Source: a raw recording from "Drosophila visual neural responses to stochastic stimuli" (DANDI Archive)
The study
The authors alter ion channel expression in single cell types of the fly motion-detection circuit and ask how input timing relates to the speed tuning of direction-selective T4 (light-edge) and T5 (dark-edge) cells. T4 receives excitation from Mi1 and Tm3 and inhibition from Mi4 and CT1.

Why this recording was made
It is one of many, across manipulated and control genotypes, collected to compare T4/T5 visual responses. This living female carries RNAi against the calcium channel cacophony in Mi4; the imaged cells are T4 and T5 in the optic lobe, expressing GCaMP6f (brighter as calcium rises). Two-photon, 930 nm. Left: fluorescence, fixed contrast. Right: dF/F against each pixel's 25th percentile in the clip, black -81.5% to white +551%, so no change is dark grey. The session used visual stimuli, but what was shown and when is not stored. Clip 0-59.69 s, 195 frames, about 0.31 s apart, each averaging 4 raw frames (first 780 of 12762); times assume 13 Hz (the series header says 3 Hz, taken to be an error). Scale unknown; orientation may be rotated or mirrored. Frames appear already motion-corrected; black margins, jumps and residual motion can affect both panels. Stripes or uniform flicker are probably stray stimulus light. No structure is labelled.

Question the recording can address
Does T4/T5 fluorescence change during this clip, and if so where, when and by how much, as distinct from movement or stray light?

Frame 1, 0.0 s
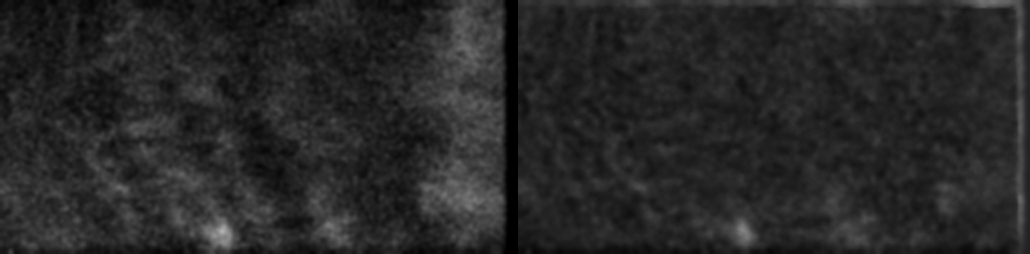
T4 and T5 neurons, the first strongly direction-selective cells in the fly's motion pathway, are mostly near their resting calcium level as the clip opens. From other work, T4 dendrites in the medulla and T5 dendrites in the lobula compare differently timed inputs from neighbouring points in space, and their axons sort by preferred direction into four lobula plate layers. Depolarization opens calcium channels, and GCaMP6f brightens as it binds the incoming calcium.

The manipulation lies upstream: Mi4, a GABAergic cell, carries RNAi against cacophony, the channel that triggers transmitter release at fly synapses. If knockdown works, Mi4 should inhibit T4 less, probably altering its speed tuning; T5, which draws on other inputs, should be affected less directly.

The sensor-expressing neuropil is dim and mottled, with a brighter band along one side that probably reflects denser processes or more sensor, since its dF/F is nearly flat. One small patch near the tissue's lower margin, with a weaker neighbour, stands out in both panels, so a few processes may hold raised calcium. Being close to the frame edge, it could also reflect displacement. Without stimulus timing, this cannot yet be called a visual response.

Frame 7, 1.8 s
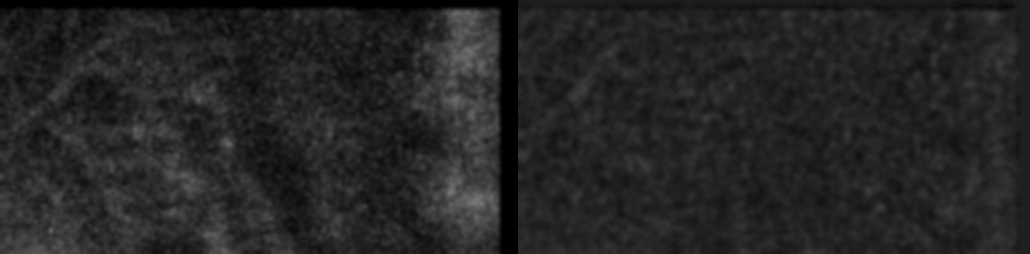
T4 and T5 show no sustained calcium rise over these 1.8 s; the tissue settles back to its resting level. The patch at the lower margin loses about two fifths of its dF/F by 0.3 s, more than half by 0.6 s, and has blended into its surroundings by 0.9 s, although a dimmer patch stays in raw fluorescence. That fall suits calcium clearance and GCaMP6f decay after a brief transient, but the brain is also moving. A thin oblique process, hardly visible at the start, becomes clear by 0.6 s and persists, while the image borders shift, so the focal plane may have drifted onto different neurites. This leaves the earlier suggestion of raised calcium in the patch open.

A few puncta, possibly T4/T5 terminals or dendritic varicosities, rise briefly to roughly 2.5 times baseline at 0.6 s and fade over the next second in dF/F. A short transient is possible, but it coincides with the movement and cannot be separated from it. The bright band stays nearly flat in dF/F, which still fits denser processes or more sensor rather than activity.

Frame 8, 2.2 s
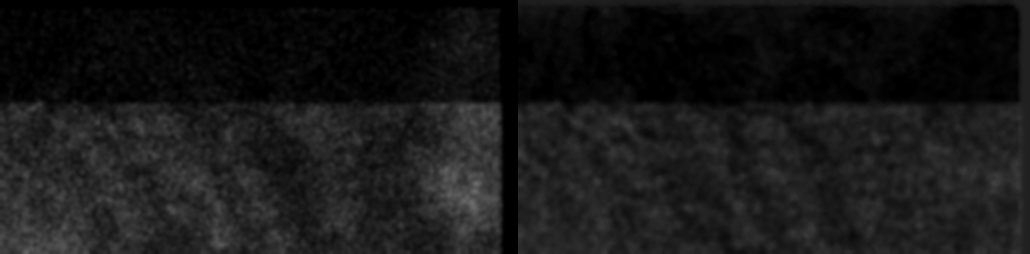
T4 and T5 show no believable calcium change here; the brain has probably lurched, or the motion correction has misjudged its position. Fluorescence collapses across the upper part of the field along a straight edge that cuts through the bright band and dim neuropil alike. Real inhibition would follow cells or layers, and GCaMP6f's resting fluorescence leaves little room for so deep a fall within 0.3 s. The faint signal left there would fit tissue being present in only some of the four averaged raw frames, with empty margin in the rest.

Below the edge, the neuropil keeps its fluorescence, but its puncta blur into oblique streaks. The slight, patchy dF/F rise there probably reflects brighter processes displaced over dimmer pixels, not depolarization. This strengthens the earlier case for movement, perhaps from the fly's own muscles, and says nothing about how losing Mi4 inhibition affects T4.

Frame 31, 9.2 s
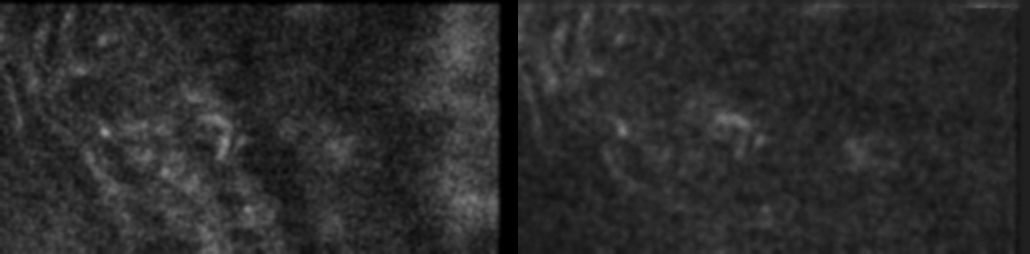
A subset of T4/T5 processes probably undergoes a calcium rise here, the first convincing candidate in the clip. The upper tissue is cut off again at 2.5 and 3.1 s; the neuropil then returns to near its resting level by 4.6 s and stays flat in dF/F through 8.0 s. Thin curved processes show faintly from 8.6 s. By 9.2 s, a hooked neurite, a nearby punctum, those curved processes and a diffuse patch closer to the bright band stand out in both panels, the hooked one very roughly doubling or more.

The oblique neuropil pattern and the bright band largely hold their places, and the bright processes lack matching dark shadows, so sideways movement explains this poorly. A shift in depth could still bring new neurites into focus. From about 7-8 s the whole field, bright band included, also slowly brightens, probably from stray light of the visual display. The local processes rise well above that lift, so stray light does not explain them.

Such a selective pattern would suit neurons tuned to direction or to one part of visual space, and a brightening display makes visual drive plausible; spontaneous activity remains possible. Whether weaker Mi4 inhibition contributes cannot be judged without a control.

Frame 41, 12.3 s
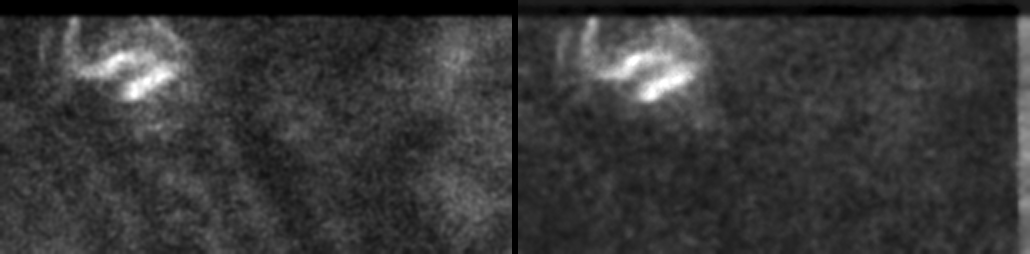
Calcium probably rises in two separate groups of T4/T5 processes, one after the other. The hooked neurite and its neighbours brighten into a branched cluster by 9.8-10.2 s, fade by 10.8 s and are gone by 11.4 s. That fall suits calcium clearance and GCaMP6f decay, although the image borders shift and fine processes blur at the same time, so some loss may be defocus.

A different group then lights up against the upper margin at 11.7 s. By 12.3 s, two thick oblique branches and thinner curved processes are several-fold above baseline, the strongest change so far. The border hardly moves between these two moments, and the bright band and remaining neuropil only follow the slow, field-wide lift, so sideways motion or stray light explains this poorly; a depth shift could still contribute.

Five other flies of this dataset, three of them genetic controls, also show strong local T4/T5 activity between about 11 and 12.3 s of their recordings. A shared visual stimulus is therefore likelier than spontaneous firing, and successive activity at separate sites could mean neurons with different receptive fields or preferred directions being driven in turn.

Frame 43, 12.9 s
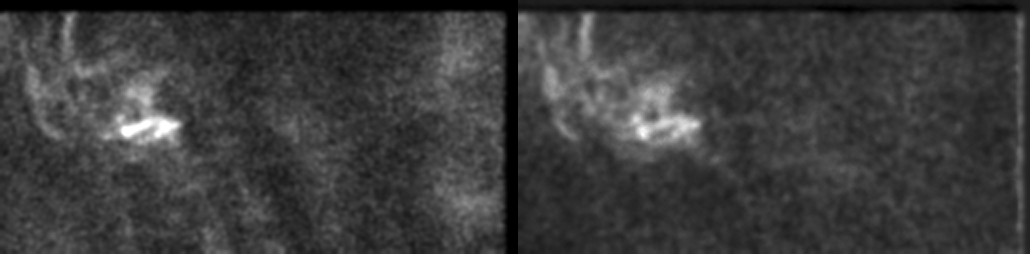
Calcium activity in the T4/T5 processes passes to neighbouring branches, from the upper margin deeper into the neuropil. The two thick branches dim roughly in place by 12.6 s while another lights up just below them. By 12.9 s the upper branch has nearly gone, the middle one is a faint patch, and the lower one is sharp and is the brightest process in raw fluorescence. Its dF/F is lower and uneven, partly because its pixels start from a higher baseline. A thin curved process to one side also becomes clear.

The borders and bright band shift much less than the active site, and the fading branches overlap in time with the new one, arguing against simple sideways displacement. A depth shift could still swap neurites in and out of focus.

From other work, the optic lobe neuropils are built of retinotopic columns [PMC6361130], so a moving edge could recruit neighbours in sequence. Other flies of this dataset show activity travelling across the field at the same time, which favours that reading over spontaneous activity. Any Mi4 effect is untestable here.

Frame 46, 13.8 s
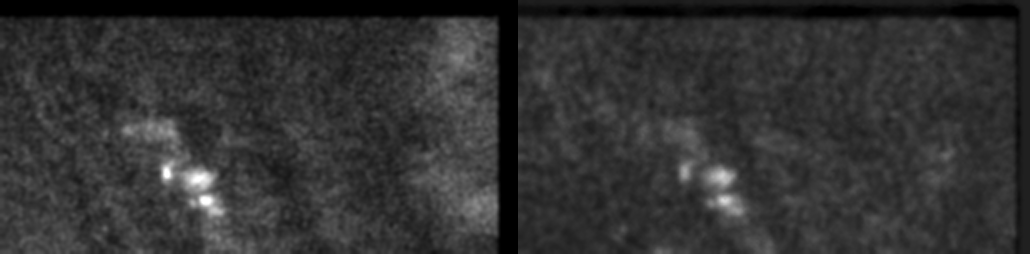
Calcium activity in T4/T5 processes continues deeper into the neuropil, as a sequence of local, brief rises. The lower branch peaks at 13.2 s, near the top of the dF/F scale, so its lower dF/F at 12.9 s partly meant it was still rising, not only that its baseline was high. It dims in place by 13.5 s and is nearly gone in dF/F by 13.8 s, a pace that fits GCaMP6f decay. Three compact puncta, possibly varicosities or terminals, light up beyond it at 13.5 s and persist.

Branch and puncta glow together at 13.5 s and hold their places while the image borders shift, so this is not one structure sliding; a depth change could still contribute. A separate patch nearer the bright band also flares at 13.2 s and fades.

The front has advanced steadily for about 2 s, while the stray light rose and while activity also travelled across the field in other flies. A stimulus crossing neighbouring receptive fields is now the likeliest cause. If the rising light reports a bright edge filling the display, T4 should dominate, but the sensor is in both types, so that is a guess.

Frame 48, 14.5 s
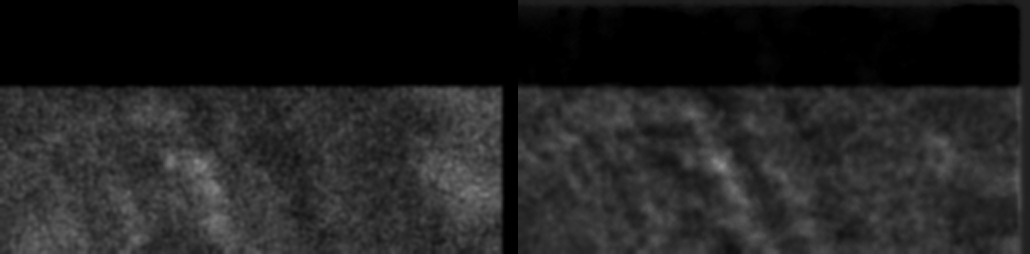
Calcium in the three puncta falls quickly, ending this run of T4/T5 activity within the field, before the brain probably lurches again. By 14.2 s the puncta and the fainter curved process beside them have dimmed markedly in both panels without moving. The image borders and bright band barely shift over that step, so sideways motion cannot explain the loss. A fall this fast suits calcium extrusion and buffering, followed by GCaMP6f decay, once depolarization ends, though a small depth change remains possible. No new group clearly lights up farther along, so a stimulus crossing receptive fields would have to have stopped or left the imaged region; a spontaneous burst would also simply end.

At 14.5 s the upper tissue is cut off along a straight edge, as at 2.2 s but more completely, and the remaining neuropil blurs into oblique streaks. The brightest streak runs through the puncta's former site, so it probably mixes residual calcium with smeared resting fluorescence. It is not evidence of fresh depolarization.

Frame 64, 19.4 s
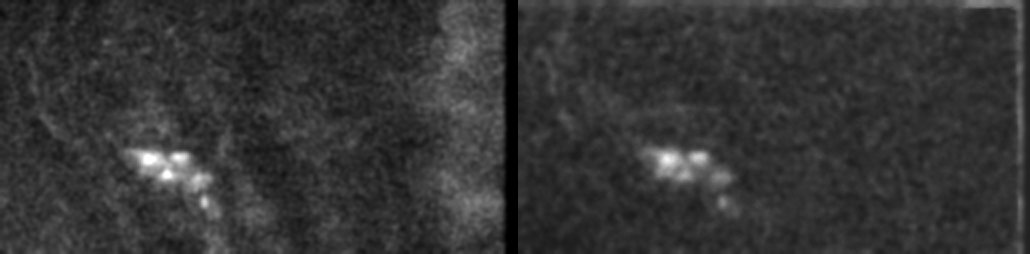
A compact group of T4/T5 puncta, probably varicosities or terminals, goes through repeated calcium rises once the tissue recovers from the lurch. The puncta, at the site active at 13.5 s, are modest at 16.0 s, brighter at 16.9-17.2 s, nearly back to baseline in dF/F by 17.8 s, bright again at 18.5 s and low once more at 18.8 s. By 19.4 s they hold their places while neighbours on their upper side join at several-fold dF/F, making this a gain of active sites rather than one cluster sliding.

A thin curved process some distance away also dims at 17.8 s and returns, so depth movement may contribute to the earlier waxing and waning. It explains the final rise less well: that process does not brighten to match, and the bright band stays near its level.

No front travels here; activity recurs at one site and extends slightly backward while the stray light is steady. Other flies of this dataset are mostly quiet over these seconds, so this is unlikely to be a response to another shared moving edge. Spontaneous bursts, or a response to the static display, fit better.

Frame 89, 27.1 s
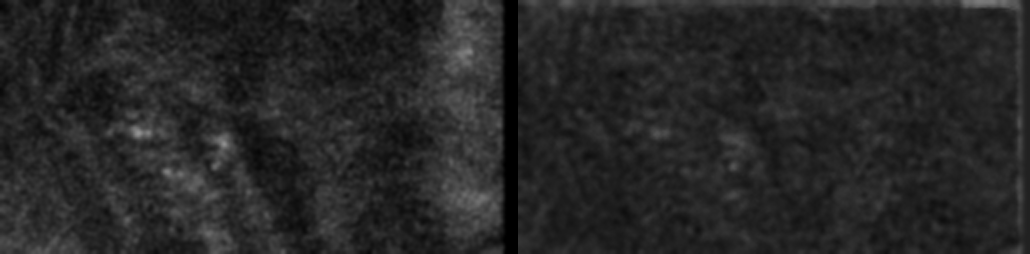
The puncta's calcium falls back to rest, then a second wave of activity passes through the T4/T5 processes. The cluster dims in place by 20.6 s and is gone in dF/F by 21.2 s, as expected from calcium clearance and GCaMP6f decay once drive stops. The neuropil stays free of local activity through 23.7 s, while the field-wide stray light fades.

A group against the upper margin lights up strongly at 24.3 s, and by 24.6 s several patches from there into the mid neuropil are well above baseline. By 25.8 s these have largely faded, while an elongated process and puncta deeper in, close to the earlier cluster, are bright, along with a separate punctum nearer the bright band. Two of these sites persist faintly at 27.1 s, dimming in place.

The borders shift during this burst, so focus may contribute, but far less than the active site moves. This repeats the inward order of 11.7-13.8 s at a similar pace, and in three other flies of this dataset activity crosses the field at the same time, so a recurring stimulus sweep is likely. The stray light is now falling rather than rising. If that reports a dark edge covering the display, T5 should dominate, which these signals cannot confirm.

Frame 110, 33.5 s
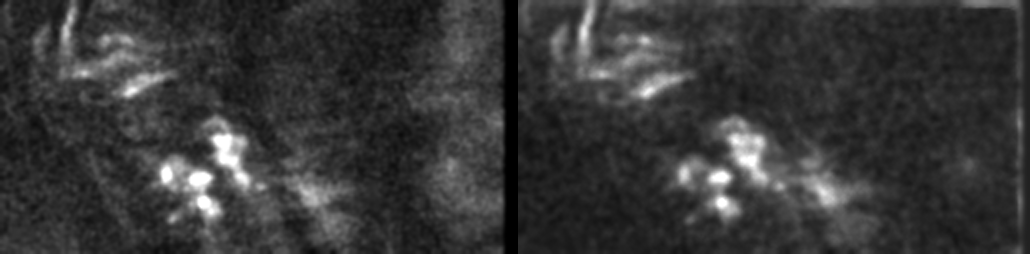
T4/T5 processes at widely separated sites are now active together, in the broadest and strongest calcium rise so far. First, a thin curved process near the upper margin brightens by 28.3 s, a hooked neighbour joins by 28.6-29.2 s, and after a second rise near 30.5 s both fade by 32.6 s while the puncta's site stays flat. The large burst starts at 32.9 s, when that curved process brightens again and a separate patch appears at the lower margin. By 33.2 s the patch is stronger and has extended upward, and branches below the curved process are bright. At 33.5 s the puncta reach the top of the dF/F scale, with the diffuse patch beyond them still bright.

The curved process has the same shape and place at 30.2 s, when the puncta were silent, so a depth shift explains their rise poorly. The field-wide stray light returns from 32.9 s, but is far weaker than these sites.

Two groups therefore start almost together, and the lower one spreads outward from its margin rather than inward. All five other flies of this dataset also become active within about a second of this time. A shared visual stimulus reaching different receptive fields is likelier than a spontaneous burst.

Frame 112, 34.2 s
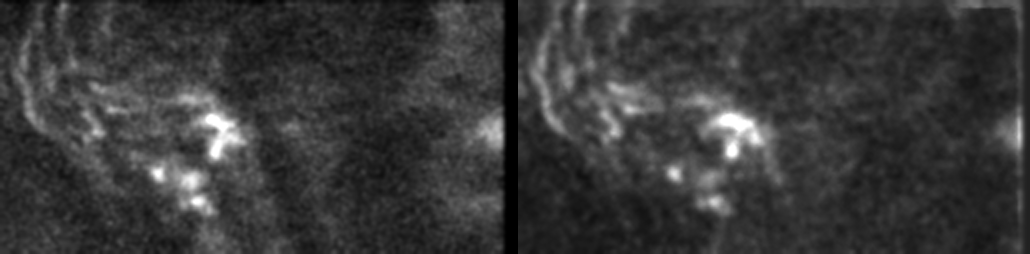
Calcium activity is moving outward through the T4/T5 cluster, continuing the spread from the lower margin. The diffuse patch beyond the cluster, active first, nearly vanishes by 33.8 s. The lower puncta then dim roughly in place, losing about a third of their dF/F by 34.2 s, while the cluster's upper part stays near the top of the scale and changes from a compact clump into an arch with a separate punctum. The leading activity thus shifts toward the upper margin in each frame. Early sites fade as calcium clears and GCaMP6f decays, while later ones are still rising.

At the same time the oblique branches near the upper margin fade, and long curved neurites with short branches become visible beside them. They could be newly active or newly in focus. The resting tissue's texture is no more altered at 34.2 s than at 33.5 s, so a large depth shift is not needed, though a small one could reshape the arch. A patch at the bright band's outer edge may be another active site or displaced tissue.

The wide co-activation at 33.5 s is therefore best read as one moment of a travelling response.

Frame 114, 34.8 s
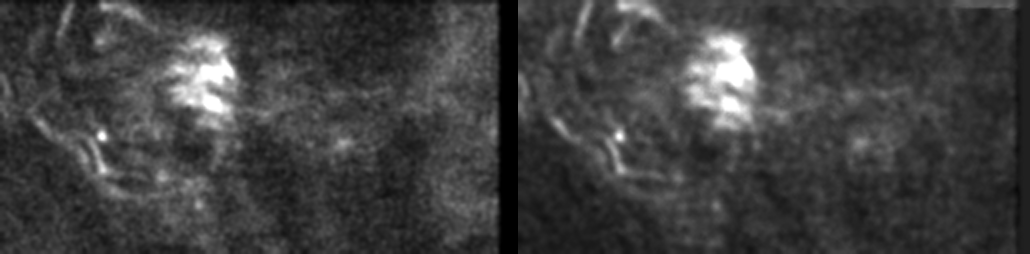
Calcium activity in the T4/T5 processes spreads from the cluster toward the upper margin, opposite to the inward order of 11.7-13.8 s. By 34.5 s, a dense group of branches just above the arch is at the top of the dF/F scale. By 34.8 s it reaches still nearer the margin, where another oblique branch appears, while the arch's lower stem has nearly vanished.

The stem and lower puncta dim almost in place, and a nearby hooked neurite and its punctum hold position from 34.5 to 34.8 s, so sideways sliding cannot explain the spread. Focus is less secure: the long curved neurites of 34.2 s are replaced by other segments, and the patch at the bright band's edge disappears. The new group's changed texture at 34.8 s may be partly a new optical slice.

In all five other flies of this dataset, activity at about this time also travels opposite to its own direction at 11-14 s. A stimulus crossing the retinotopic array in the opposite direction is thus the likely cause, rather than spontaneous recruitment of neighbours. The stray light is rising again, so a light edge driving T4 is a reasonable guess.

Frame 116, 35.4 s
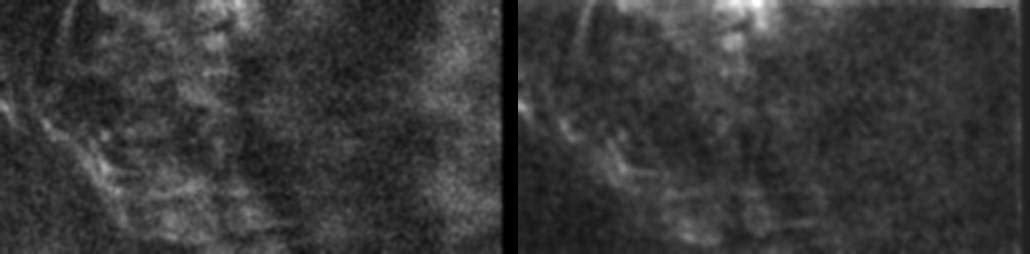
The calcium rise in the T4/T5 processes continues outward to the upper margin while the cluster behind it returns toward rest. At 35.1 s the cluster's lower branches have already lost most of their signal. Its uppermost punctum is still near the top of the dF/F scale, and new patches have lit up beyond it. By 35.4 s that punctum is faint but hardly displaced, and the strongest activity lies against the margin, where more may be hidden outside the field.

The hooked neurite keeps its place throughout, so the cluster has not simply slid outward. A fall this fast is plausible for calcium clearance and GCaMP6f decay, but the isolated punctum beside the hooked neurite also dims and faint processes appear near the lower margin, so defocus probably adds to it.

From the lower margin at 32.9-33.2 s to the upper one at 35.4 s, activity has crossed the field in little over 2 s, close to the pace of the inward run at 11.7-13.8 s. Retinotopic recruitment by a stimulus moving the opposite way is therefore the likeliest account. The bright band follows only the modest field-wide lift, so stray light does not explain the local sites.

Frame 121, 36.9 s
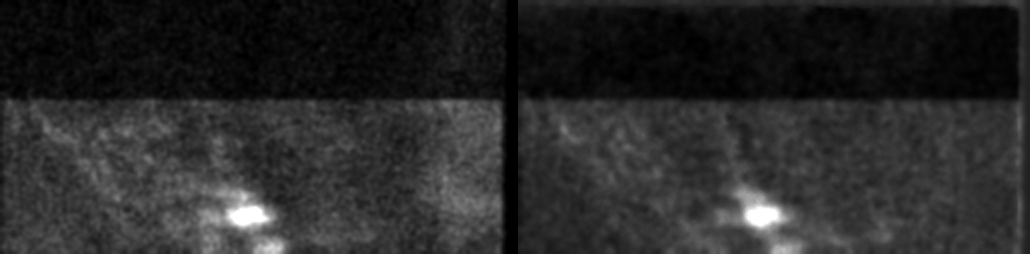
A compact T4/T5 varicosity or terminal near the lower margin probably undergoes a strong calcium rise, while activity at the opposite margin ends. The upper group is almost gone by 35.7 s. Such a large loss within 0.3 s is fast for GCaMP6f decay alone, and nearby neurites change shape too, so displacement or defocus probably contributes.

The lower punctum and a weaker neighbour appear at 36.0 s and persist at 36.3 s, before the brain probably lurches again and the upper tissue is cut off. The punctum keeps roughly its place and stays compact, unlike the streaks at 14.5 s. Between 36.6 and 36.9 s it reaches the top of the dF/F scale and a second punctum brightens beside it, although the cut edge does not move. The bright band remains nearly flat, so sideways motion or stray light explains this poorly; a depth shift could add to it.

Activity jumping to the far margin does not continue the outward order, so a new stimulus or spontaneous burst is likelier.

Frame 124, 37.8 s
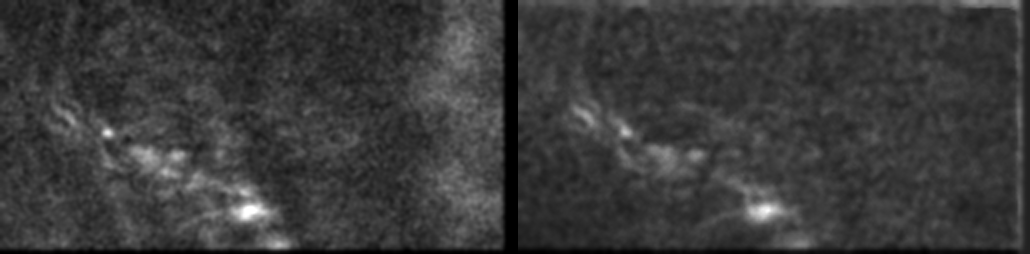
The lower T4/T5 varicosity or terminal keeps its calcium high, and by 37.8 s an oblique chain of neighbouring processes probably becomes active too. Once the upper tissue returns at 37.2 s, the lower punctum is still compact, in nearly the same place and several-fold above baseline, so the lurch did not create its signal. It dims only slowly through 37.8 s, suggesting that calcium entry continues or GCaMP6f is decaying gradually.

At 37.5 s the chain is only a faint band with a weak punctum. At 37.8 s paired thin neurites, that punctum and a patchy branch group running toward the lower punctum stand out together, well above baseline but weaker than it. The lower punctum's stable position argues against sideways motion. Focus is less certain: fine neurites sharpen and the bright band's texture changes, though its dF/F stays nearly flat.

The chain's sites brighten too closely together to give a direction, so a second stimulus response and a shared spontaneous burst remain equally plausible.

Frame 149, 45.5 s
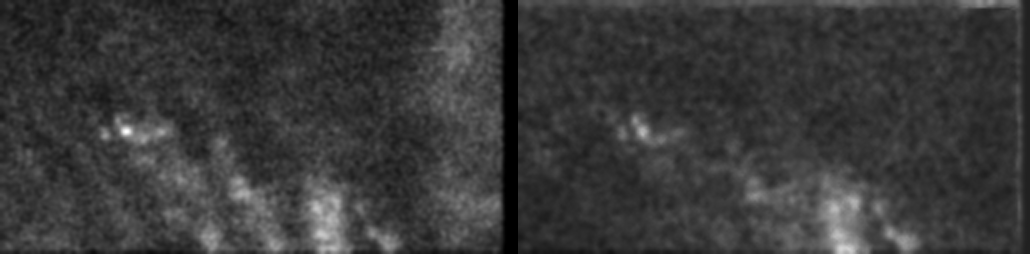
Calcium in the T4/T5 chain and lower varicosity clears unevenly, a neighbouring cluster then stays active, and a new rise appears at the lower margin. The varicosity rebounds to the top of the dF/F scale at 38.5 s and drops at 39.1 s, partly because the tissue shifts. It is near rest by 40.3 s. One chain punctum stays well above baseline in its 37.8 s position through 40.9 s, parts of the chain brighten again at 40.6 s, and a thin process running toward the bright band glows weakly at about 41-42.5 s.

By 43.1 s, a small curved, branched cluster is active near the old chain and holds its shape and place through 45.5 s. Puncta just beyond it brighten at 44.3 s and have dimmed by 44.9 s. At 45.2 s a separate site at the lower margin jumps to the top of the dF/F scale, and by 45.5 s broad patches extend from it back into the neuropil.

Nothing bridges cluster and margin, so this is not one inward sweep. The long-lasting cluster, unmatched by bursts of similar strength in most other flies of this dataset, suits local spontaneous firing or a response to a static display. The sudden rise at the lower margin resembles the start of the outward run at 32.9-33.2 s.

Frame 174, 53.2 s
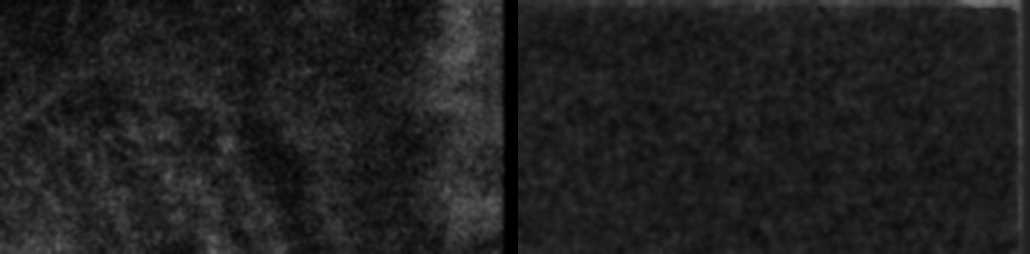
Calcium activity crosses the T4/T5 processes from the lower to the upper margin, then the imaged processes return to rest. At 45.8 s a compact pair of sites in the mid neuropil is at the top of the dF/F scale while the lower patches begin to fade. At 46.5 s these sites dim as long curved neurites and a site above them light up. By 46.8 s that upper site, probably a varicosity or branch point, is near the top of the scale, joined to a long forked neurite, with a separate punctum nearer the bright band. A continuous signal along the neurite suggests calcium rose through much of one cell or bundle. At 47.4-47.7 s a branched group glows against the upper margin, and by 48.0 s mainly an oblique neurite remains.

The mid-neuropil sites dim in place, so sideways motion explains little; focus may contribute. The crossing takes about 2.5 s from its start at 45.2 s, outward as at 32.9-35.4 s. In three other flies of this dataset, activity also crosses now, opposite to their 23-26 s direction, so a returning stimulus is likely. The stray light falls from about 46.5 s, so a dark edge driving T5 is a reasonable guess.

Weak puncta and a thin process linger until about 51 s; dF/F is almost flat by 52.0 s and flat at 53.2 s, as expected once calcium entry stops and GCaMP6f decays.

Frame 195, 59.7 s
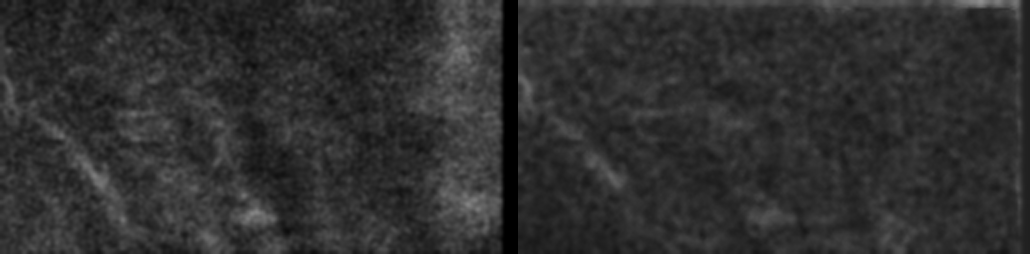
The T4/T5 processes stay at rest until about 57 s, then calcium probably rises in another burst, weaker than the strongest earlier ones. At 57.5 s, thin curved processes and a patch near the upper margin brighten faintly. By 58.5 s a branched clump in the mid neuropil, a long oblique neurite and a short segment at the edge away from the bright band are clearly above baseline. The clump is strongest at 58.8-59.1 s. By 59.7 s it is gone and weaker patches glow near the lower margin, while the neurite dims in place in dF/F.

The neurite's steady position argues against sideways motion, though fine neurites sharpening suggests some focus change. The whole field also lifts from 57.5 s, bright and dim tissue by similar amounts, which fits stray display light returning rather than widespread activity. The local sites exceed it.

The order is loosely inward, but the closest match is the burst at 9.2-10.8 s, which lit the same clump as the stray light first rose. Recurrence of one pattern at the same phase of the light favours repeated visual stimulation over spontaneous bursts. Any Mi4 effect needs stimulus timing and controls.

